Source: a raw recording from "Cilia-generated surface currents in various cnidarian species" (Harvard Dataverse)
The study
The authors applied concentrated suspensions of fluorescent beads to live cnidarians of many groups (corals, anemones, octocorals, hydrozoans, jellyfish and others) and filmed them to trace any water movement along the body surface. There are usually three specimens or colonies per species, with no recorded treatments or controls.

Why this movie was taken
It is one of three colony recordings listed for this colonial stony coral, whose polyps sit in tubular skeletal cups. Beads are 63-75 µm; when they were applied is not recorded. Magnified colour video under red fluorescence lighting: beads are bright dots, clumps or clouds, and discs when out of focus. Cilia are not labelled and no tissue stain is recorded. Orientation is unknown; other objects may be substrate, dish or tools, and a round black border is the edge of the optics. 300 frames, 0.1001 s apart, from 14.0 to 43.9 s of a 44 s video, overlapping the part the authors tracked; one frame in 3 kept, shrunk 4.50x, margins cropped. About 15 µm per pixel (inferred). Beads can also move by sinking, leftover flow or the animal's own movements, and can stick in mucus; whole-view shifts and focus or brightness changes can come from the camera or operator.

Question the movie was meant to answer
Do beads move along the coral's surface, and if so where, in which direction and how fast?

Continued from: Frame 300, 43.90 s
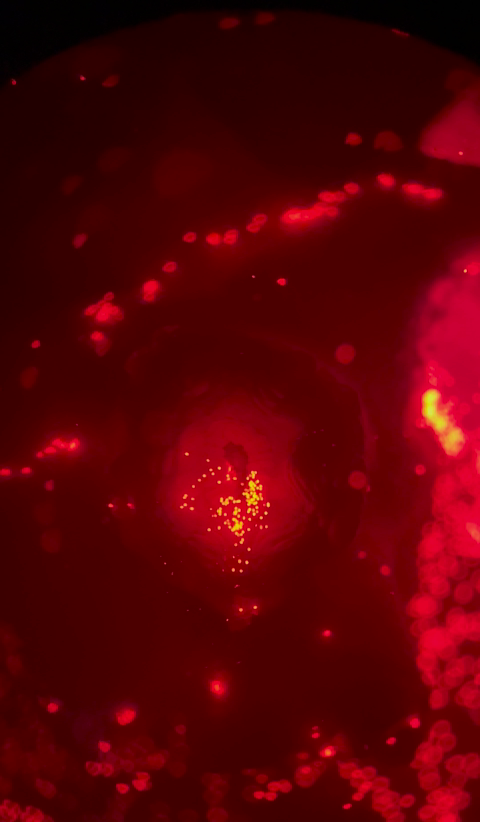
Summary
The coral polyp exposes a disc of ciliated epidermis around a slit-like mouth nearly 1 mm long; in other corals, such cilia and mucus move particles for feeding or cleaning. Here, pipette-delivered beads reveal two systems of movement. From 14.0 to about 20 s, spent jets roll into rings and spread around the polyp, carrying nearby beads. Over the disc, beads begin to creep mouthward by about 16 s, and from about 17 to 28 s they close on the mouth region from opposite sides. Averages are about 0.1 mm/s at 18-22 s, with single beads at 0.3-0.4 mm/s, then fall. The beads stall a few tenths of a millimetre short of the slit, and on some sides those nearest to it edge away. By 32.0-35.8 s some beads move outward, and by 39.6 s several return. From 39.6 to 43.9 s the patch shifts slowly in both directions, while water beyond the rim keeps moving in opposing layers at roughly 0.3-0.9 mm/s. Throughout, the polyp neither contracts visibly nor changes its mouth outline. I called it expanded because the disc is spread open, but no clear tentacle ring is visible, so its tentacles may be retracted.

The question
The movie answers partly. Beads do move across the disc. More than about 0.6 mm from the slit the average movement is toward the mouth, roughly 0.1 mm/s until 22.5 s, 0.04 mm/s to 28 s and 0.02 mm/s or less afterwards. It comes from opposite sides, so one uniform current cannot cause it. Nearer the slit beads drift slowly away, at about 0.01-0.05 mm/s, and the two movements meet about 0.5 mm from the opening. In black corals, ciliary flow runs up to the mouth and then spreads sideways toward the tentacles [PMC13319206], so local ciliary transport is plausible. Its weakening as the jets decay, and the lack of a cilia-inhibited control, mean that injection flow, eddies, sinking, sliding mucus and water entering or leaving the mouth are not excluded. Faster streams beyond the rim mostly trace residual circulation, and ingestion is not shown.

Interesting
1. The bead patch persists around the slit's narrow end, while the opposite half of the disc is nearly clear by 35.8 s. The densest spot lies where inward and outward movements meet. Opposed ciliary tracts or an outflow from the mouth could hold it there, or simply tilt and where beads landed. The recording filed as colony #3 appears to show the same polyp outline and surroundings, and there too beads at first come in from the margin and later spread from the slit. That supports the pattern but may not be an independent animal. Test: rotate the polyp, vary the delivery side, and use neutrally buoyant beads and killed or cilia-inhibited polyps.

2. The bead signal on the disc falls by about a third from 22 to 43 s, although few beads are seen to leave and fixed beads keep their brightness. Beads may be stacked, covered by mucus or swallowed unseen at the slit; a bead that reached the open part stayed visible above it. Confidence in the fall is high, in its cause low. Test: film closer, at several depths, and count beads expelled later.

3. A pair of beads settles on a small knob of tissue at the disc margin and stays fixed from about 21.5 s to the end despite nearby flow. In the recording filed as colony #3, beads also gather at that knob. Local mucus or tissue adhesion is likely, but sheltered water is possible. Test: label mucus and apply gentle, calibrated flow.

4. The polyp shows no visible response to bead contact or jets. It may reject inert particles without chemical food cues, or already have its tentacles withdrawn. Confidence in any explanation is low, with one polyp over 30 s. Test: compare plain and food-extract-coated beads in expanded polyps, filming tentacles and mouth for longer.

